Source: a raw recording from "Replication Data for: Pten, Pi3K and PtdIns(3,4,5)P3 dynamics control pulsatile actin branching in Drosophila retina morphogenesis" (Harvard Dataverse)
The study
The authors film living Drosophila retinas (pupal, inferred; exact age not recorded) by confocal microscopy, mostly one projected stack a minute for about an hour. They compare wild-type eyes with eyes altered in Pten, Pi3K or Rac, using reporters of junctions, F-actin, myosin II, Abi, PIP3 and other proteins. In general, each ommatidium has four cone cells inside two primary pigment cells, surrounded by lattice cells and bristles.

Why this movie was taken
It is one of several wild-type recordings of the same reporter, collected for comparison with Pi3K21B and pten3 mutant eyes. A single grey channel shows ubi-GFP::Abi, a subunit of the WAVE regulatory complex, which promotes branched actin assembly. The view is face-on; 64 frames about 60 s apart, 0 to 63.0 min; 0.106 µm per pixel. No stimulus is recorded. Stacks were z-aligned, Gaussian-smoothed and z-projected, so depth is lost and fine detail softened; no drift correction is listed. The eye is curved and the slab thin, so dark edges, changes in visible area and overall fading can reflect focus drift or bleaching; sudden whole-field jumps are probably stage, focus or animal movement. Contrast is fixed within the movie, but brightness is not comparable between movies.

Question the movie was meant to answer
Where is Abi in the wild-type retina, and does its level or distribution change over about an hour?

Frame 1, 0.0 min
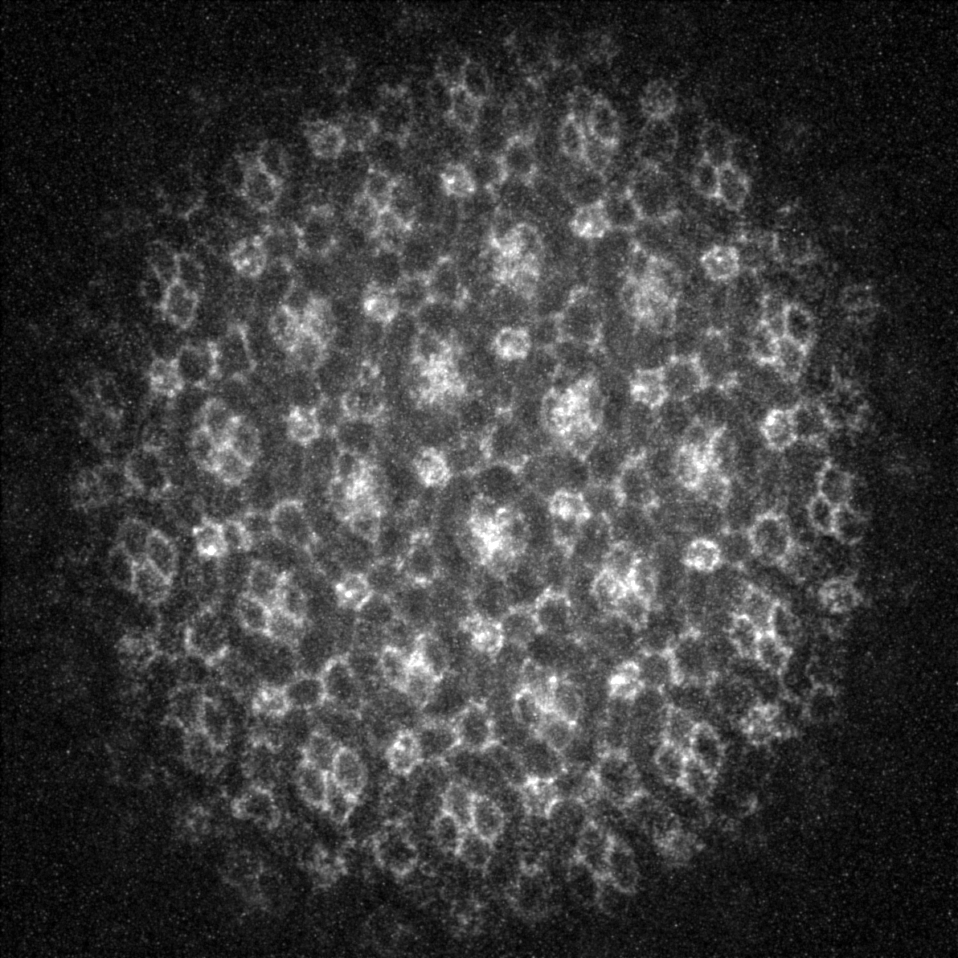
This is the pupal *Drosophila* retina, an epithelium of repeating ommatidia. In each one, four cone cells sit inside two primary pigment cells, and lattice cells and mechanosensory bristles separate neighbouring units. Abi belongs to the WAVE complex, which, when activated by Rac and membrane phosphoinositides such as PIP3, drives Arp2/3 to build branched actin. In epithelia this actin can push membranes together and help contacts re-expand against myosin II contraction. The recording sets the wild-type baseline of where Abi sits and how steady it is, for comparison with eyes altered in PI3K signalling.

At the start, the ommatidial lattice is already in place. Abi is enriched in the cone-cell groups, outlining the four cells and their shared contacts toward the eye's margin but forming broad, grainy patches over them near its centre. Because the eye is curved, that difference may come from sampling different depths rather than from different cell states. Compact, bright rings between ommatidia are probably bristle cells, and fainter outlines beside them probably lattice cells. The primary pigment cells around the cones look dim and diffuse. Since the ubi promoter is broadly active, these contrasts probably reflect protein recruitment, membrane density or stability more than cell-specific expression. One frame cannot show turnover or actin assembly.

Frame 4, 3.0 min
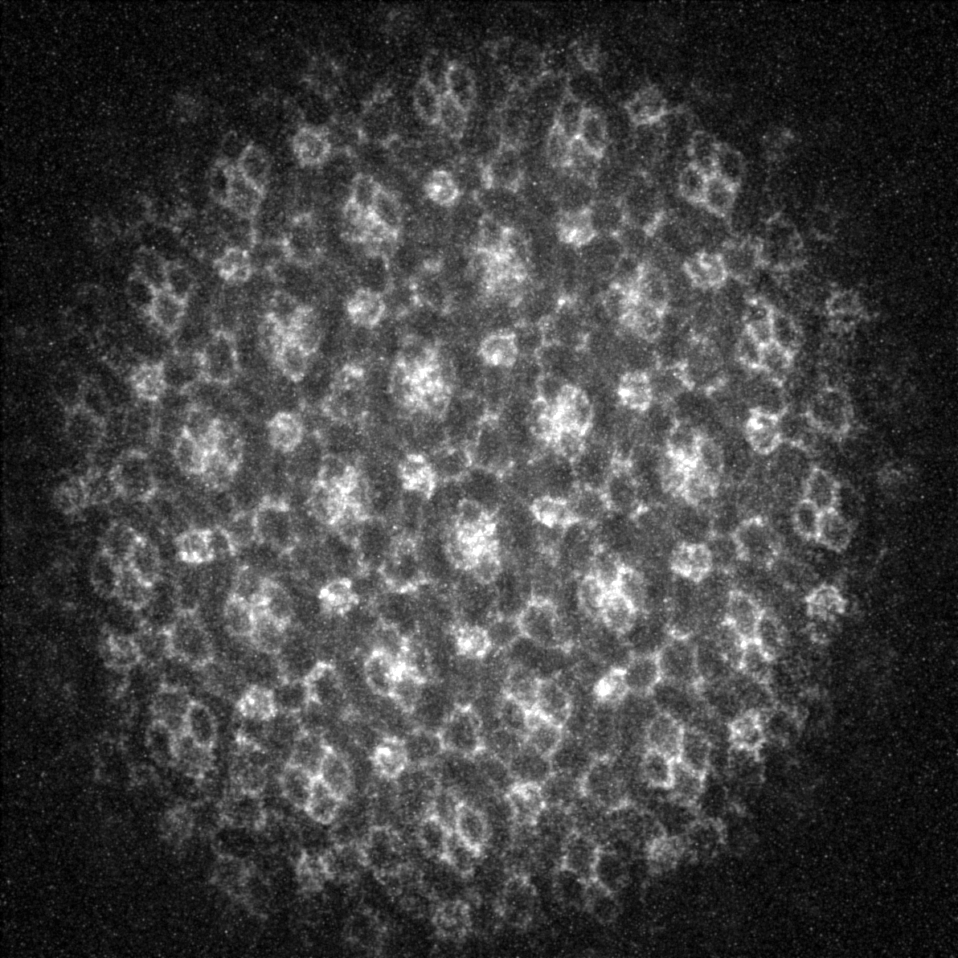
Abi keeps the same tissue-level distribution, strongest in the cone-cell groups and probable bristle cells and weak in the primary pigment cells, while its fine pattern inside those cells looks different from minute to minute. The ommatidia shift together by about 1.6 µm without any visible neighbour exchange, so this is probably whole-eye or stage movement rather than cell rearrangement.

In the cone group toward the lower part of the close-up area, Abi becomes clearer along the shared contacts by 1 min and remains so at 3 min, while nearby bristle rings change from round to flattened or uneven. WAVE complex exchanging at membranes, with local bursts of branched actin, could do this within minutes, and elsewhere such pulses help contacts re-expand after myosin-driven shortening. But outlines also sharpen in cone groups at the upper margin, and the visible part of the eye widens by about 7%, so a change in sampled depth may explain part of it. The centre brightens by about 5% in the first minute and then holds. That step is small and comes with the widening, so it probably reflects focus rather than new Abi.

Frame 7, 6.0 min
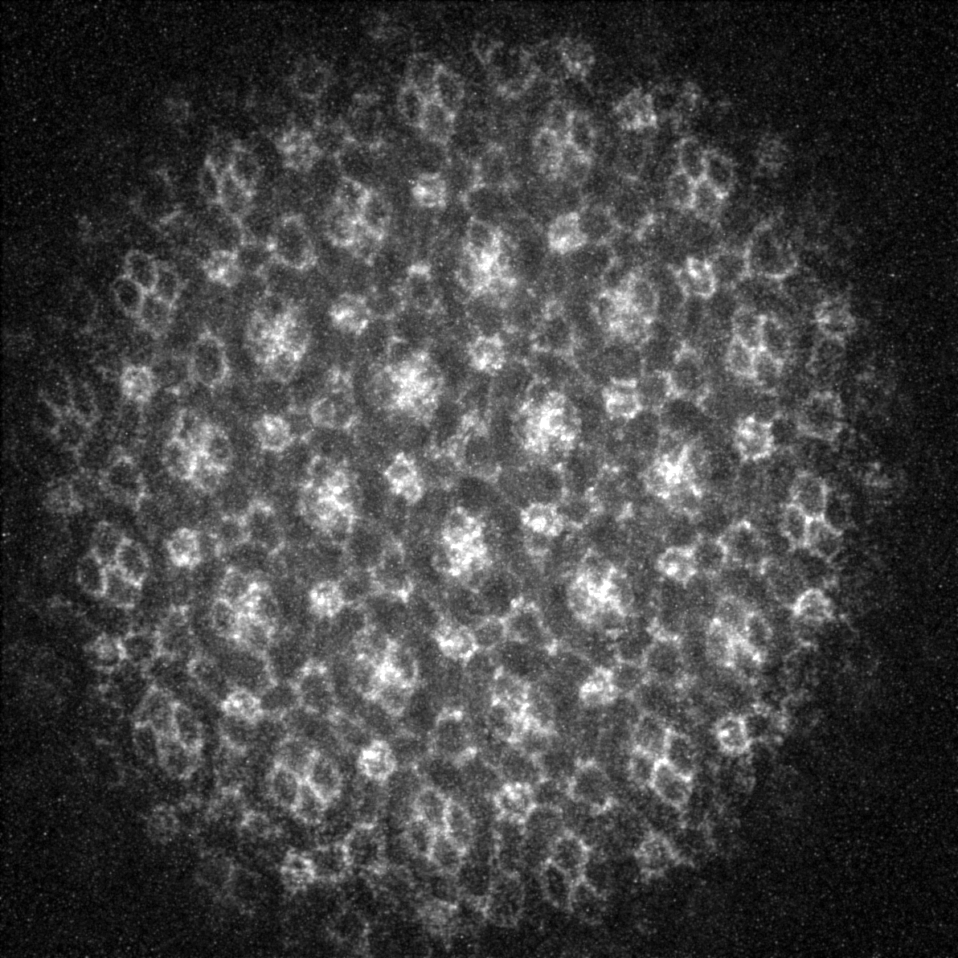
Abi keeps its steady cell-level distribution, concentrated in the cone cells and probable bristle cells and low in the primary pigment cells, with no neighbour exchange. The visible part of the eye goes on widening, to about 10% more than at the start, while the centre holds its brightness, so the extra signal is newly sampled tissue rather than more Abi per cell.

The lower cone group that had clear Abi-lined contacts at 3 min becomes a grainy patch by 5 min and stays patchy at 6 min, and its neighbour toward the lower-right margin also loses definition. Cone groups at the left margin instead show sharper outlines by 6 min. On a domed eye, a plane sinking slightly deeper would widen the visible area, bring apical contacts into view farther out and leave groups farther in sampled below them. The earlier sharpening therefore probably owed more to depth than to Abi recruitment, and the grainy patches are more likely Abi deeper in the cone cells than Abi on their apical surface.

Probable bristle cells change individually: one flattened ring rounds up by 5 min, while another, compact and bright, becomes more open. Local actin remodelling could do this, but Abi alone cannot show it.

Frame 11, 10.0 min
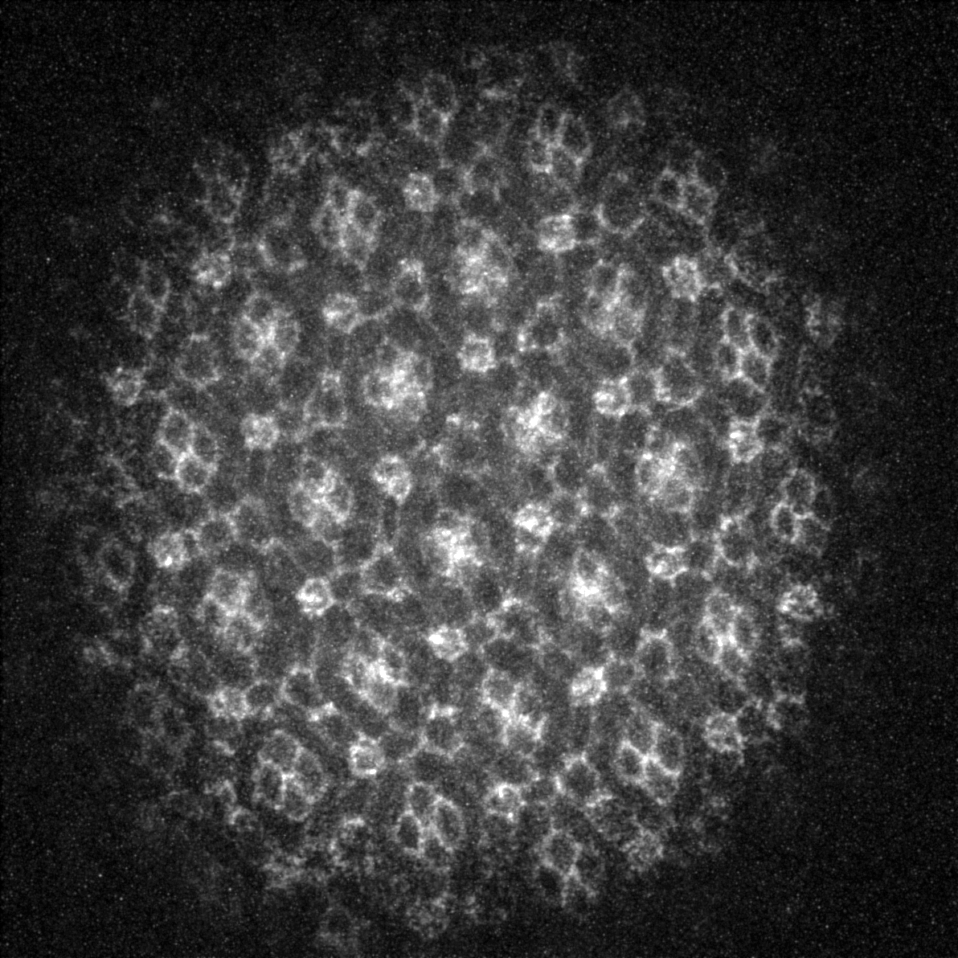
Abi keeps its cell-level pattern, strong in the cone cells and probable bristle cells and low in the primary pigment cells, with no visible neighbour exchange. What changes, and abruptly, is the tissue level being sampled. Between 7 and 8 min the visible part of the eye shrinks by about 14%. Cone groups at the left, lower-left and lower margins fade in that single minute, while several groups one row farther in, grainy until then, at once show four Abi-lined cells with clear shared contacts and keep them at 10 min. Coordinated Abi recruitment would not readily explain sharpening that follows the retreating edge; a focus reset or a small movement of the eye along the optical axis would.

On a domed eye, the margin should be sampled nearest the apical surface and the centre deeper. The outlines are therefore most likely Abi at apical contacts and the grainy patches Abi deeper in the cone cells.

Abi-lined lattice-cell outlines also become clearer near the centre, including a narrow cell below a bristle by 10 min. Junction remodelling could narrow such a cell, but the sampling shift could simply have revealed it.

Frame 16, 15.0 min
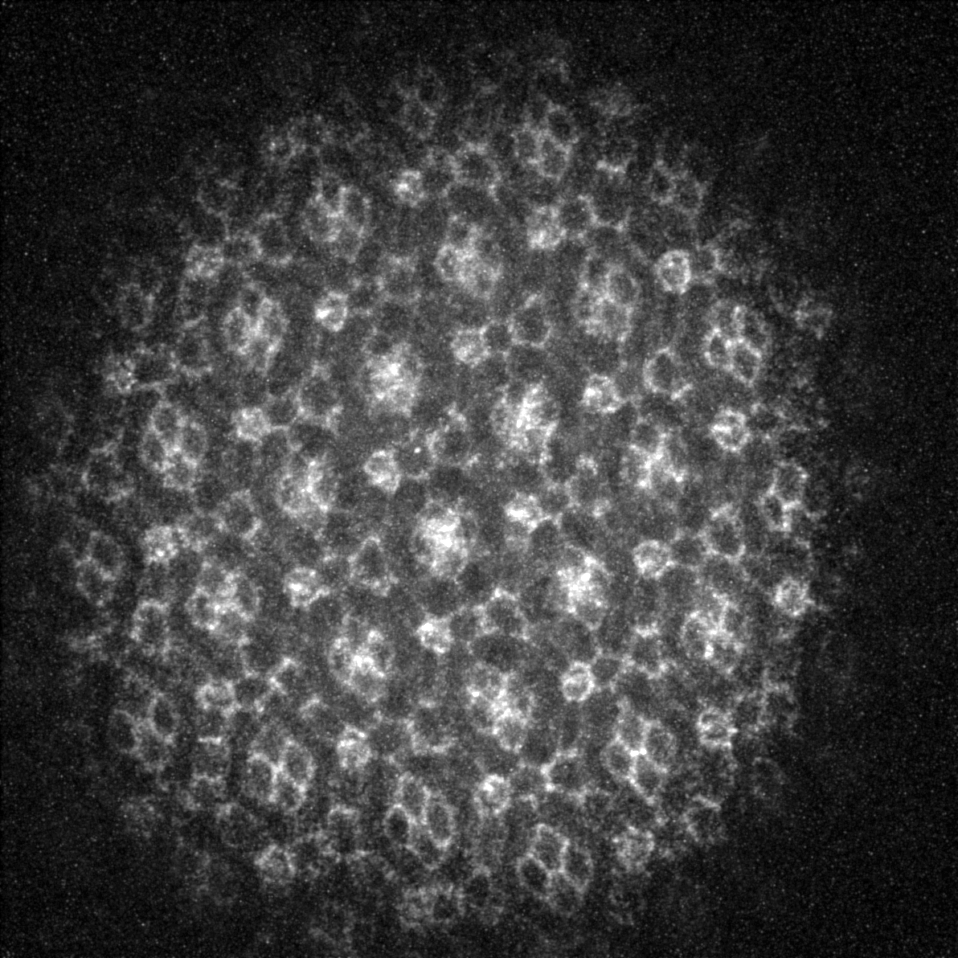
Abi keeps its division between cell types, high in the cone cells and probable bristle cells and low in the primary pigment cells, and the ommatidia show no visible neighbour exchange. Cone groups at the left, lower-left and lower margins regain Abi-lined outlines by 15 min, while those along the upper margin dim. The left group just inside the edge, crisp at 10 min, becomes broader and grainier. This reversal suggests the eye has tilted or shifted in depth again, and supports outlines as apical contacts and grainy signal as deeper Abi.

The lower-central cone group shows Abi along its shared contacts at 12–13 min, then looks patchy again. WAVE complex could cycle on and off those membranes this quickly, but one brief episode cannot be separated from depth changes. A flattened probable bristle ring toward the right opens by 13 min and stays rounder. The narrow lattice cell noted at 10 min is no longer distinct, so it probably reflected sampling rather than lasting junction narrowing.

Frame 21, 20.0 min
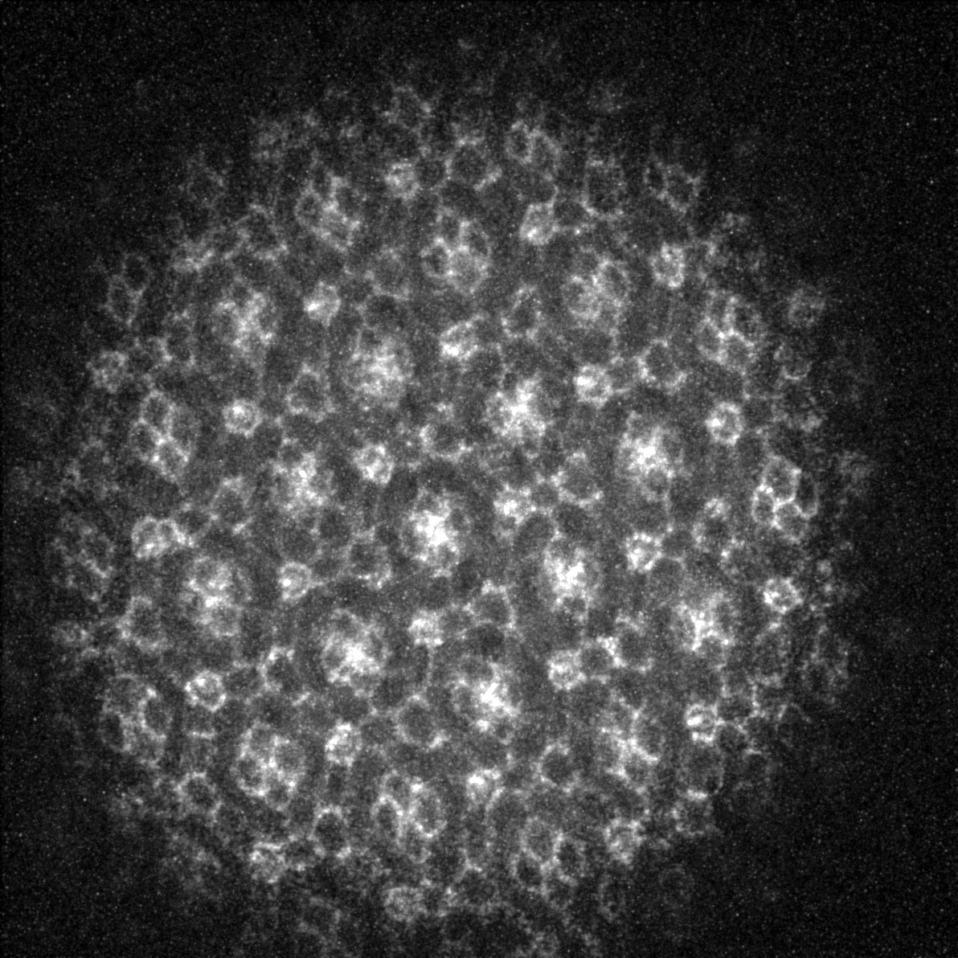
Abi keeps its division of labour between cell types, strongest in the cone cells and probable bristle cells and weak in the primary pigment cells, with no neighbour exchange and no clear change in total level. The sampled depth shifts again. Cone groups toward the lower and lower-right margins, which had crisp Abi-lined contacts at 15 min, become broad and grainy, while two upper groups resolve into separate Abi-outlined cells by 20 min. These opposite changes again fit a small tilt better than Abi leaving some cone contacts and joining others.

Central cone groups hold a steadier pattern: Abi is brightest in their core, where the four cells meet, with a dimmer surround. This probably reflects Abi-rich membranes crowded together below the apical junctions, though cytoplasmic or vesicular Abi could contribute.

One lattice cell toward the lower left shows brighter patches along its outline at 16 and 19 min, fading soon after. WAVE-driven actin pulses could act this fast, but such flicker does not establish recruitment.

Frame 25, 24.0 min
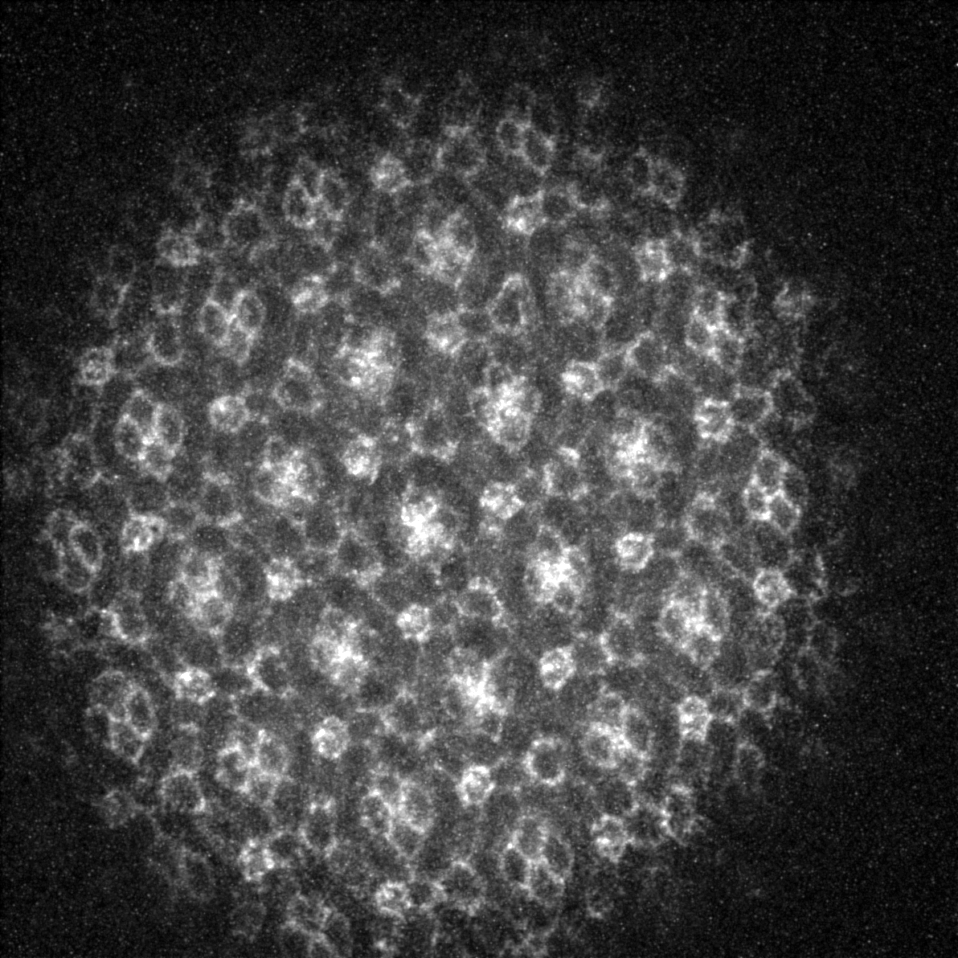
Abi keeps its cell-type pattern, high in the cone cells and probable bristle cells and low in the primary pigment cells, while the ommatidia drift together by about 1–2 µm without neighbour exchange. An upper-left cone group, grainy at 20 min, shows separate Abi-lined cells by 24 min, and a group at the far-left margin also sharpens. The upper-central group that was resolved at 20 min turns grainy from 21 min. Such opposite changes again fit a tilt that samples apical contacts on the left, more than local WAVE recruitment or loss. Central cone groups keep their Abi-rich cores, so that pattern is persistent.

One lattice cell in the upper centre, already tapered but small at 20 min, becomes taller over 22–24 min and gains a nearly continuous, pointed Abi outline by 24 min. Lattice junctions pulled by myosin II or pushed outward by branched actin could reshape it this quickly, but a change in depth could also reveal a different cross-section. Several probable bristle cells open into clearer rings, with the same ambiguity.

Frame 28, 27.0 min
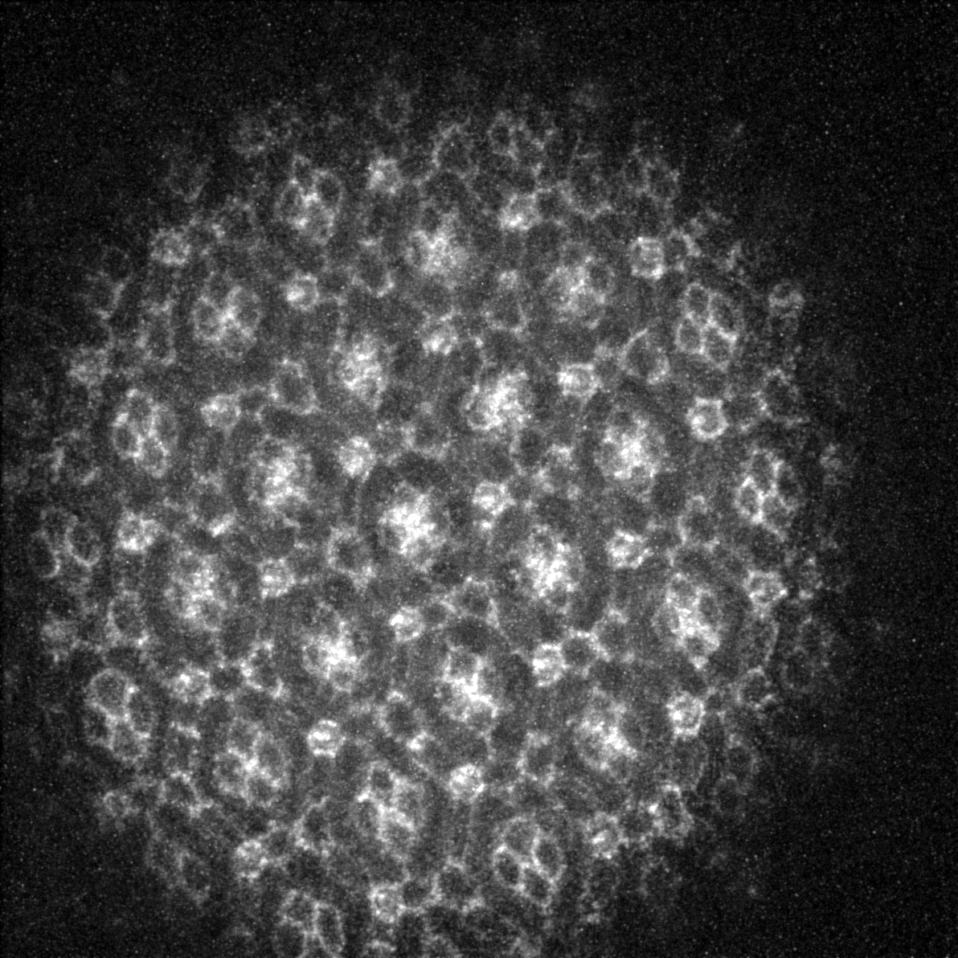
Abi keeps its cell-type pattern, high in the cone cells and probable bristle cells and low in the primary pigment cells, with no neighbour exchange or clear overall trend. The apical sampling swings back: the upper-left cone group that was crisp at 24 min turns grainier, while one near the upper-right margin resolves into four Abi-outlined cells by 27 min. Tilt remains the simplest explanation. Central cone groups retain Abi-rich cores.

The tall, pointed lattice cell noted at 24 min still shows its tapered Abi outline at 25 min, breaks up from 26 min and looks shorter and rounder by 27 min, so that shape was transient or a depth effect. A lower lattice cell, a round Abi ring at 24 min, appears smaller and more angular from 25 min onward. Myosin-driven contraction of its contacts could do this, but so could sampling another level.

Faint arcs become easier to see in some primary pigment cells around the cones; Abi may lie along cortical actin or cell edges there, which this reporter alone cannot distinguish.

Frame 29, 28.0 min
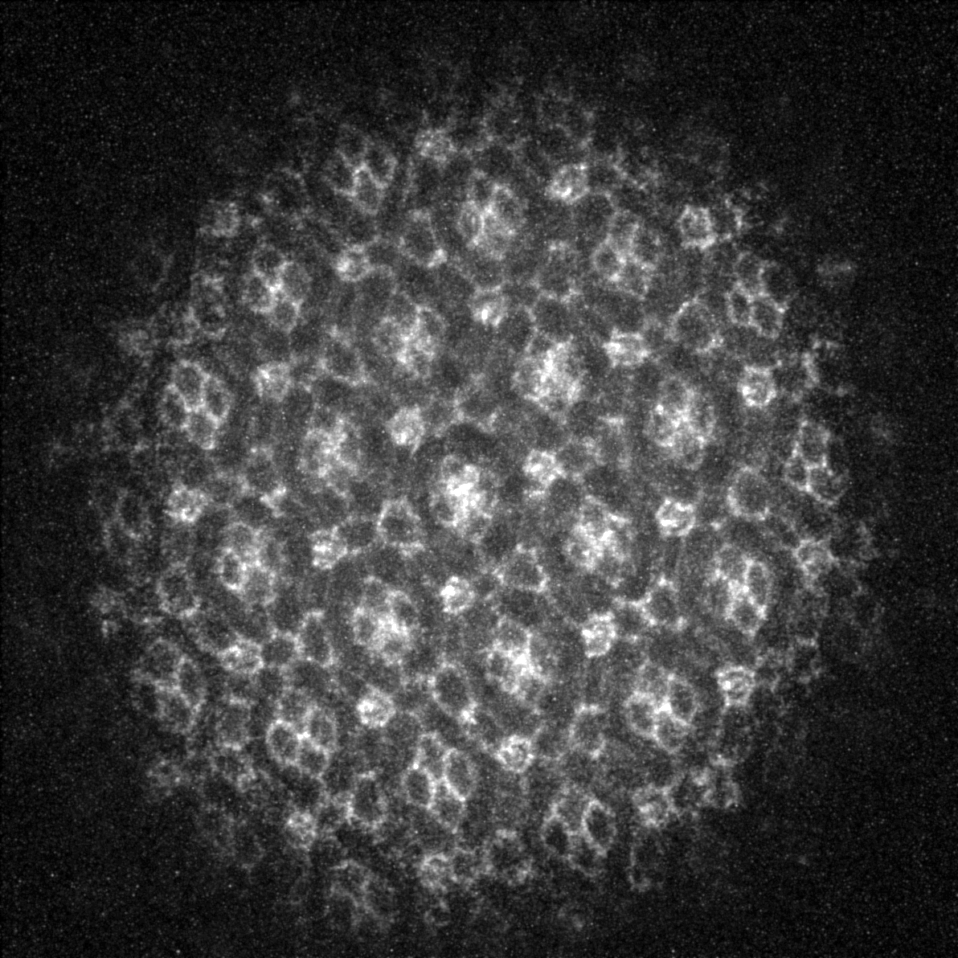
The whole epithelium jumps together by about 6 µm in one minute, far faster than the earlier drift, yet every ommatidium keeps its neighbours. Stage or animal movement is therefore much more likely than cell rearrangement.

The sampled depth changes too. Cone groups one row in from the edge, broad or grainy at 27 min, now resolve into Abi-outlined cells along the lower, right and upper sides, while several outermost groups on the left and bottom dim. Because this happens on several sides at once, it looks less like the earlier tilts than a plane moved toward the top of the domed eye. It supports outlines as apical contacts and grain as deeper Abi, since a coordinated WAVE recruitment would not also dim the outermost groups.

Central cone groups keep Abi-rich cores, and probable bristle cells stay bright. Some lattice outlines near the centre become clearer, which the depth change alone could explain. Abi's cell-type pattern thus survives the jump, but brightness before and after it should be compared cautiously.

